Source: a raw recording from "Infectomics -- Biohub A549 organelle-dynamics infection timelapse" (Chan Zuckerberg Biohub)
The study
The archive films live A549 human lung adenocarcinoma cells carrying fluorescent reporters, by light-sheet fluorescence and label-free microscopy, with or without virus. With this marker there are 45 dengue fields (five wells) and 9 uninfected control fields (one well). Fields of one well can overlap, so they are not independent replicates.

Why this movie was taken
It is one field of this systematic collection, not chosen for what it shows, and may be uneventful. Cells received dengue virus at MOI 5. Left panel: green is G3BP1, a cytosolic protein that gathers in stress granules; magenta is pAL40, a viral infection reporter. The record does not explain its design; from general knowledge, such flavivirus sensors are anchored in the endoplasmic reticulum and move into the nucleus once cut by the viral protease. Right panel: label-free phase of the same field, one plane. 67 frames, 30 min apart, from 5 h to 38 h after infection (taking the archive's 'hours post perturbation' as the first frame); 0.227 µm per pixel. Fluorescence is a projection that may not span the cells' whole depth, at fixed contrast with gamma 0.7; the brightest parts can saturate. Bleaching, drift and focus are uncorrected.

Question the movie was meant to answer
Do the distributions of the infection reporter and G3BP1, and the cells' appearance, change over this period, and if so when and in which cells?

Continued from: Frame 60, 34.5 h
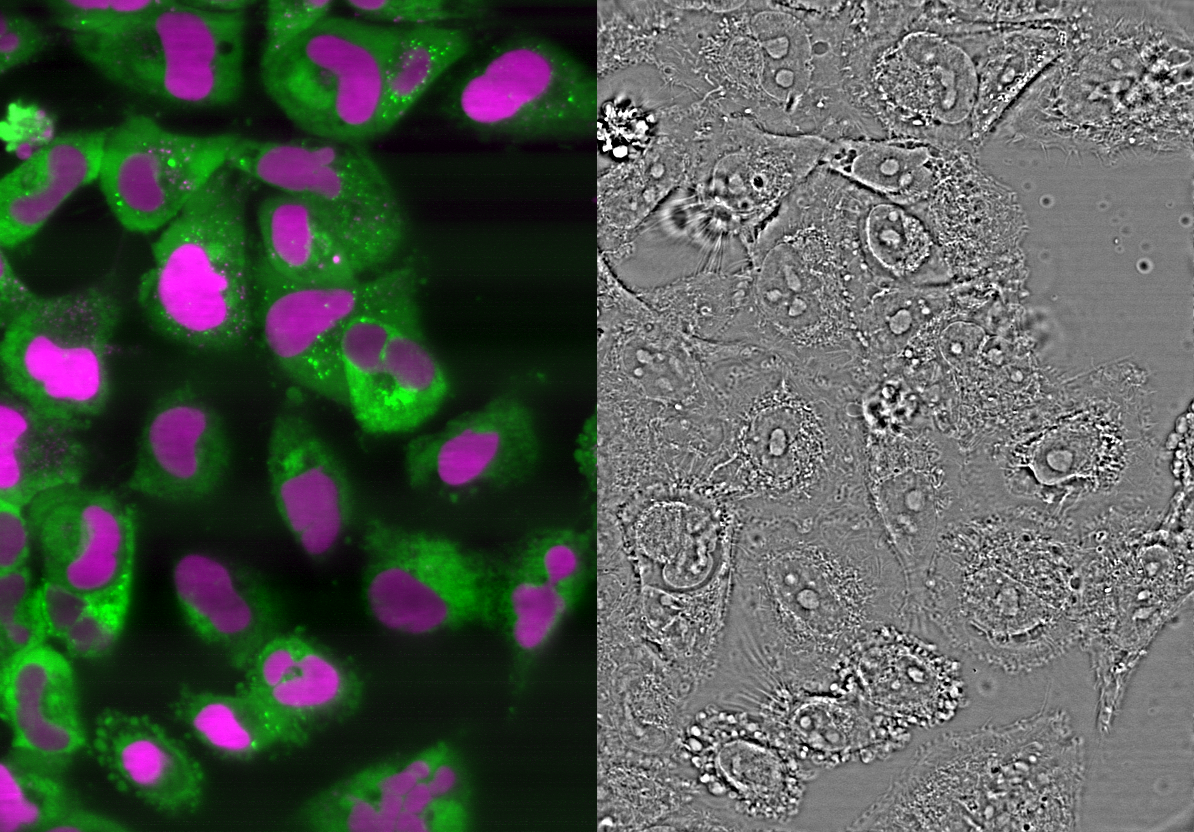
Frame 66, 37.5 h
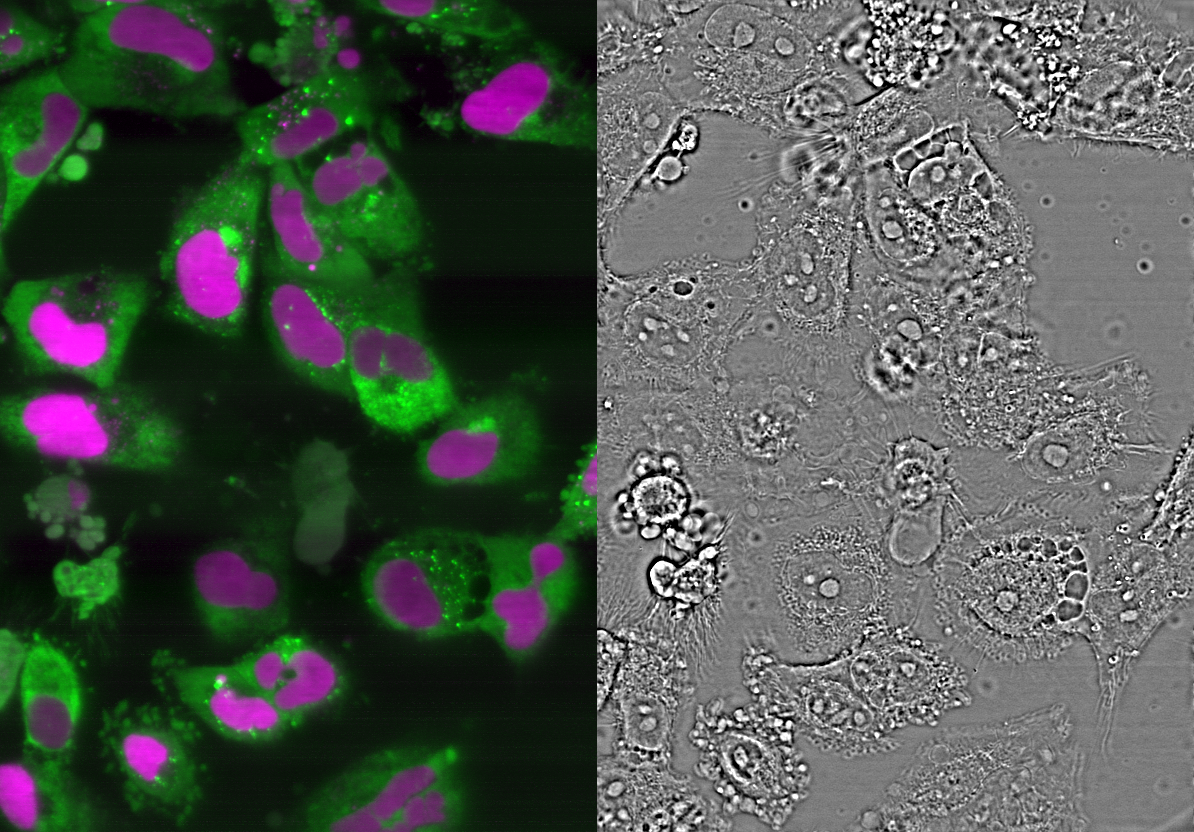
Death now outpaces division: six cells collapse and none visibly enters mitosis. The cell left of centre is flat at 35.0 h, blebbed by 35.5 h and a fading ball by 36.0 h. Its elongated neighbour rounds up at 36.0 h around a shrinking nucleus, then pales into a ghost with a swollen blister by 37.5 h, so its membrane has probably failed. A left-edge pair collapses from 36.5 h; at the upper edge, the small-nucleus cell goes by 36.0 h and its crescent-nucleus neighbour by 37.0 h. Shrinkage followed by cytosol loss fits apoptosis with secondary necrosis, though other lytic death is possible. The clustering suggests shared infection timing or local signals, both untested.

Granules remain a poor predictor: the first victim had diffuse G3BP1, while the upper-left survivor's coarse puncta brighten. Several of the brightest pAL40 nuclei also survive. Beside the brightest upper nucleus, G3BP1 compacts into a stable body from 35.0 h; a right-hand cell gains puncta and vacuoles together from 35.5 h.

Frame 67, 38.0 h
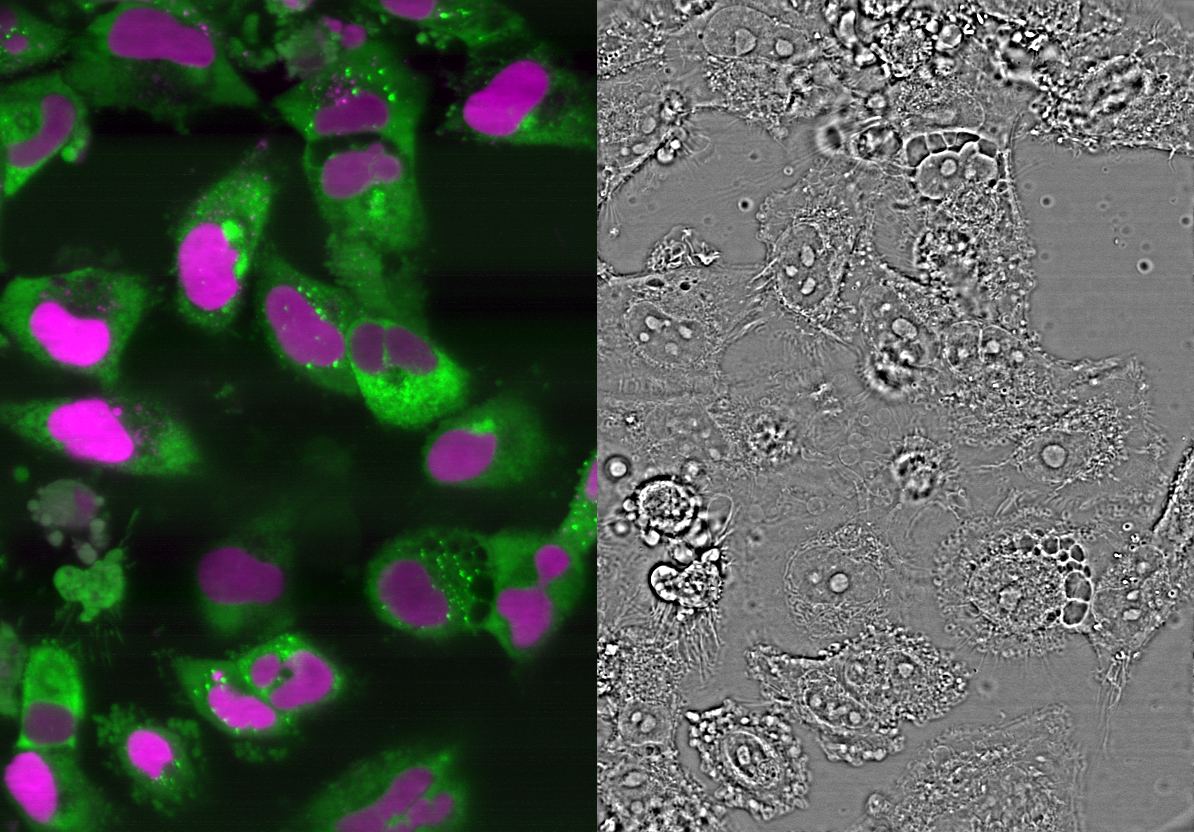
Cell loss continues to the last frame. In the upper cluster, the cell with an elongated, pAL40-positive nucleus was spread at 37.5 h. By 38.0 h that nucleus is gone, and a dense, beaded body in the label-free view lies over a pale G3BP1 patch beside its former place. No rounded mitotic cell replaces it, so it most likely collapsed and died within half an hour. The cell with the brightest upper nucleus now stands apart, having withdrawn its process toward the cluster, perhaps because adhesion there was lost. The central ghost also loses its blister and remaining G3BP1 signal, consistent with completed membrane failure.

Survivors keep remodelling. Fine G3BP1 puncta beside the oval nucleus below become coarser and fewer, suggesting coalescence, while the compact body beside the brightest nucleus persists. Vacuoles form a G3BP1-free arc above the lobed nucleus. Several of the brightest pAL40 nuclei remain in spread cells, though many surviving nuclei are dimmer than at 25–27 h, through bleaching, dilution or falling reporter synthesis. Probable cleavage, granules and death are still not tightly coupled cell by cell. As a population the change does depend on virus: uninfected fields at 38 h keep spread cells, mostly dark nuclei and diffuse G3BP1.

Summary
Dengue's protease probably frees pAL40 from its membrane anchor, while stalled translation can gather G3BP1 into stress granules. At 5 h, pAL40 lay mainly in puncta beside mostly dim nuclei, and G3BP1 was diffuse. From about 9 h, pAL40 rose in nuclei without division, fitting cleavage; some nuclei also gained it as they reformed after mitosis (12–12.5 h). By 16 h most nuclei were positive. One excluded reporter until its cell divided at about 27 h, and a daughter then filled gradually to 32 h. Many nuclei peaked near 22–27 h and had dimmed by 38 h, perhaps through bleaching or reduced synthesis.

G3BP1 puncta first formed at 14.5 h, then came and went cell by cell, often clearing within hours and sometimes returning. Division continued until about 33 h, even in cells with bright nuclei. Two neighbours died at 18–19 h, the first granule-forming cell collapsed at 22.5 h after two waves of granules, and scattered losses followed. Six cells collapsed between 35 and 37.5 h, several close together, leaving ghosts and blebbed remnants. Many cells with bright nuclei were still spread at 38 h. Nuclear reporter, granules and death were therefore loosely coupled in single cells.

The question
Largely answered. All three readouts change. pAL40 becomes nuclear in most cells between 9 and 16 h (compare 5.0 and 16.0 h), with non-dividing cells the clearest evidence. G3BP1 condenses from 14.5 h in a minority of cells, first in a central one, and asynchronously thereafter (16.0, 23.0, 29.0 h). Appearance changes through collapse from 18 h, vacuoles from about 29 h and clustered death after 35 h (38.0 h).

Three uninfected fields filmed over the same hours keep pAL40 mostly outside nuclei, keep G3BP1 largely diffuse and show no comparable wave of collapse, whereas fields from two other dengue wells repeat the nuclear shift (from about 11–17 h), later granules and late collapse. The changes therefore go with virus exposure rather than time in culture. Limits remain: the controls share one well and may overlap, no viral antigen shows which cells are infected, the brightest signals saturate, and cells leaving the view limit individual histories.

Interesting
1. Division alone does not seem to load pAL40 into nuclei. Three divisions followed in one uninfected field left daughters with nuclei darker than adjacent reporter. The persistently dark nucleus gained only about one and a half times its signal across division (28.0 h), then rose nearly fourfold by 32.0 h without dividing. A late or secondary infection is my guess. Viral-antigen staining and a protease inhibitor or uncleavable reporter would test it.

2. G3BP1 condensation recurs in single cells. The first responder formed puncta at 14.5 h, was smooth by 19.0 h, formed them again at 20.0 h and collapsed at 22.5 h; a neighbour formed bodies at 23.5 h, cleared them by 25.0 h and regained them by 26 h. This could be oscillating translational arrest. I am fairly sure of the recurrence, less so that these are classical stress granules. Faster imaging, eIF3 and poly(A) RNA staining, puromycin labelling and PKR knockout would help.

3. Prolonged blebbing is survivable. The lower cell blebbed from about 19 h with separated nuclear bodies, respread by 28.5 h, then blebbed again. Sustained actomyosin contractility is a guess; the recovery is clear. A caspase reporter and ROCK inhibition would separate contractility from apoptosis, while a chromatin label would show whether the nucleus was lobed or fragmented.

